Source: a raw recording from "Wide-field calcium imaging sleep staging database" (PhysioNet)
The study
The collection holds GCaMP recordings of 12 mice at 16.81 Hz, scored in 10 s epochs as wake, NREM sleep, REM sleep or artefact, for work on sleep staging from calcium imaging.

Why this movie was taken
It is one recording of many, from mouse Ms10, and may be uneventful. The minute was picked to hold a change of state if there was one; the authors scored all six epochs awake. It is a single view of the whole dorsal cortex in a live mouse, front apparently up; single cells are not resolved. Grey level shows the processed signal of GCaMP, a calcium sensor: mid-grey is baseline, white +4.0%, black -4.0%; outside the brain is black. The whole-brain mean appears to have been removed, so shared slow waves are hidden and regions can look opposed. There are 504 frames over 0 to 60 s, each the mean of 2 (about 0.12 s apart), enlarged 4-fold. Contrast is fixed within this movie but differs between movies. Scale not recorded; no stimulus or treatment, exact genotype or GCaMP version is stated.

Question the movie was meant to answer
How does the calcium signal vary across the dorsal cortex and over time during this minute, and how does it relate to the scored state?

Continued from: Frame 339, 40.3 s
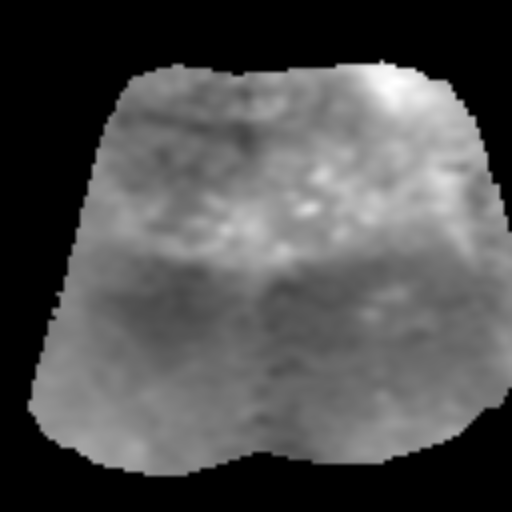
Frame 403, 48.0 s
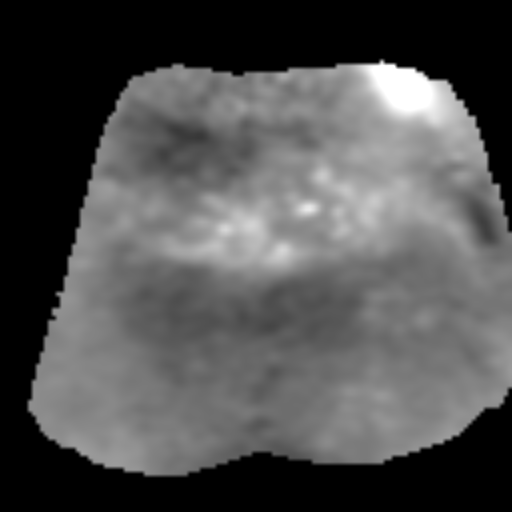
The motor and limb somatosensory cortex stays above average near the midline throughout, and a brief bilateral bout is added on top at 42.6 s, probably by a movement. Matching lateral areas of the two hemispheres, probably forelimb motor and somatosensory cortex, jump by about 1% each within 0.4 s between 42.2 and 42.6 s, stronger on the bright-flank side, while the medial core hardly changes and parietal cortex dips. They relax over the next second or so, a decay GCaMP allows. The lateral margin drops to about -2.2% in the same frames, as in earlier bouts, which again ties the bout to movement.

The medial band, by contrast, strengthens slowly, from about 0.8% at 43.4 s to 1.6% at 46.2 s, in a fixed pattern of fine bright spots. So slow and fixed a rise may be blood volume or baseline drift rather than prolonged motor drive. Parietal cortex stays low on both sides, forming an almost continuous zone by 48.0 s.

The frontal edge dims until 43.4 s, then saturates by 48.0 s as frontal cortex opposite darkens to a focal low near 47.3 s. About 4 s suits blood volume or slow displacement better than a jolt; one-sided recruitment remains possible. The lateral margin also darkens at 46.6 s without a clear lateral bout, as the frontal edge grows, so sideways tilt cannot explain everything. Active wakefulness still fits.

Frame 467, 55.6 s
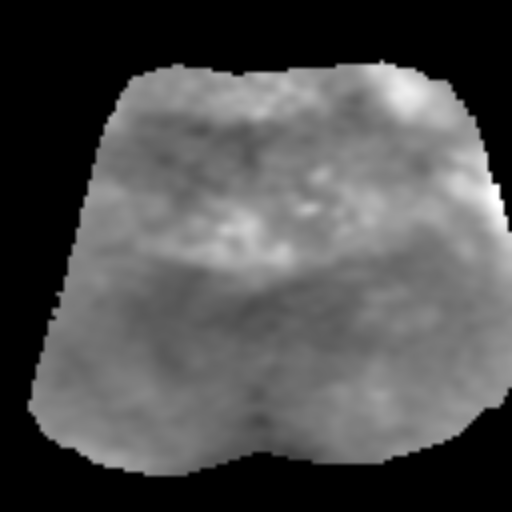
Motor and limb somatosensory cortex is recruited in three brief bilateral bouts on a steadily raised medial band, probably by three movements. Its lateral parts, likely forelimb areas, rise together by about half a percent or more around 49.3, 52.5 and 54.8 s and relax within about a second each time; by 55.6 s they are back near their lowest, while the medial core stays above 1%. Parietal cortex is low throughout and reaches its deepest, about -1.6%, at 54.6 to 54.8 s with the third bout. That contrast is regional, because the lateral losses should lift parietal cortex slightly through the mean.

Each bout arrives with a loss at the same lateral margin: to about -1.7% at 49.3 s, saturated at 52.1 to 52.6 s, and again at 54.8 s. Between the last two the margin swings to bright by 54.3 s, and it is bright again by 55.6 s. Such reversals are too fast for calcium or blood volume, and the opposite margin does not mirror them, so local displacement against a fixed feature is the likeliest cause. The frontal edge fades by 50.0 s and is bright again by 51.3 s, too quickly for my earlier emphasis on slow blood volume.

The tight pairing of margin losses with bilateral limb-area bouts is the best sign here of repeated movement in wakefulness.

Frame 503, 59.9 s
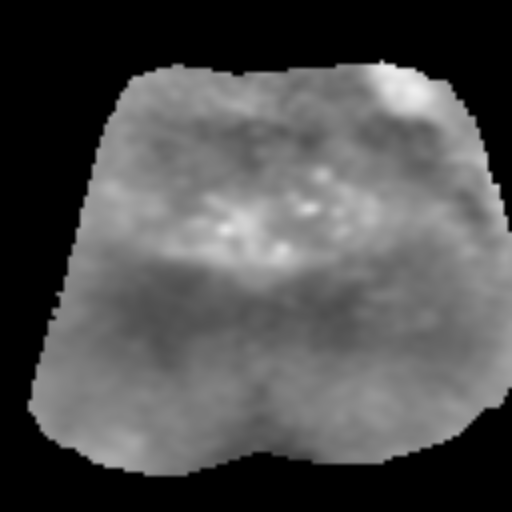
The motor and limb somatosensory cortex ends the minute still above average in both hemispheres, with two gentler swells probably driven by renewed movement or arousal. Its lateral parts rise from 55.6 s to a peak near 57.0 s, ease by about 58 s and rise again around 59.0 s, to about the same height opposite the bright flank. The medial core stays near 1.5% through both. Parietal cortex moves the other way on both sides, to about -1.7% at 57.0 s, near -1% at 57.7 s and lower again at 59.2 s, and is still low at 59.9 s. The fading lateral flank should lift it slightly through the mean, so the division is regional, from weaker recruitment or inhibition.

These swells build over a second or more and lack the sudden lateral loss that came with the brief bouts; the flank simply fades, mostly by about 58 s, and a dark spot forms within it from 58.4 s. The opposite frontal margin keeps darkening until about 58 s, roughly a second after the bright frontal edge peaks, and recovers by 59.2 s while that edge brightens again. Simple sideways tilt should move the two together, so it explains this poorly. Continued activity fits the wake score, but mean removal hides shared slow waves, so this signal alone cannot exclude sleep.

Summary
In the awake mouse's dorsal cortex, thalamic, callosal and long-range inputs make areas rise and fall together, and GCaMP reports the pooled calcium entry of many neurons. Two processes overlap here. Brief bouts recruit matching lateral areas of both hemispheres, probably forelimb motor and somatosensory cortex, within a few tenths of a second: near 2.6, 13.1, 17.4, 32.7, 36.0, 42.6, 49.3, 52.5 and 54.8 s, with a burst at 21.6 to 22.3 s that reaches the two sides in turn. Movement probably drives them; in other work limb and facial cortex follow such movements (PMC7332290). Nearly every abrupt bilateral rise comes with a loss at one anterolateral margin, probably displacement. Separately, the medial motor-limb band drifts from about -1.9% at 0.0 s to +1.5% at 59.9 s while parietal cortex drifts from about +0.6 to -1.2%. This slow division carries fixed fine spots, so prolonged motor drive is only one reading; blood or baseline drift are others. Saturated margin changes, including the opposite ones at 37.0 s, are poor evidence of neuronal activity.

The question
The movie answers this partly. Regional variation is clear: the medial band reverses from below average at 0.0 s to above average at 59.9 s, opposing parietal cortex at 30.1 and 59.9 s, and limb-area bouts punctuate the minute. The relation to state is not settled within this movie, because all six epochs were scored awake and no behaviour is shown. Another recording of this mouse helps: marginal losses at the same site recur about eight times in 30 s of wake, then are absent through NREM until its last second or so, whereas abrupt bilateral motor-limb rises continue in NREM. So the pairing, rather than the cortical rise alone, is what fits wakefulness. In two other mice margin losses did not separate the states, so this may be particular to this mouse. Mean removal still hides the shared slow waves that would help exclude NREM; if it was done by regression, as in similar mouse recordings (PMC5648115), some opposition between regions could also be created by it.

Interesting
1. The brief bouts form smooth bilateral lobes, but the slow drift is medial, sharply bordered and spotted, with spots dark at 0.0 s and bright in the same places at 59.9 s. A second awake recording from this mouse lacks a comparable drift. I am confident that the patterns differ, not why; haemodynamics, baseline drift or slow arousal could cause the drift. Reflectance images, a vessel map and a GFP-control mouse would test it.

2. Twelve of thirteen abrupt bilateral rises fall within about 0.4 s of a drop at the lateral margin. Movement could both recruit limb cortex and shift the brain, or the shift could contaminate the cortical signal. Confidence is high for the pairing, moderate for real recruitment, since the 42.6 s bout is symmetrical and relaxes over about a second. Synchronised video and a GFP control would separate them.

3. Parietal cortex opposes the medial band almost perfectly in the slow drift, but only weakly during fast events, though it rebounds as bouts end at 18.4 and 33.6 s. The rear midline is inconsistent too: it brightens as a bout builds at 32.7 s, yet peaks at 37.1 s as one collapses. Inhibition, weaker recruitment, displacement or mean removal could each contribute; confidence in mechanism is low. Analysis without mean removal, then interneuron silencing and retrosplenial electrodes, would test it.

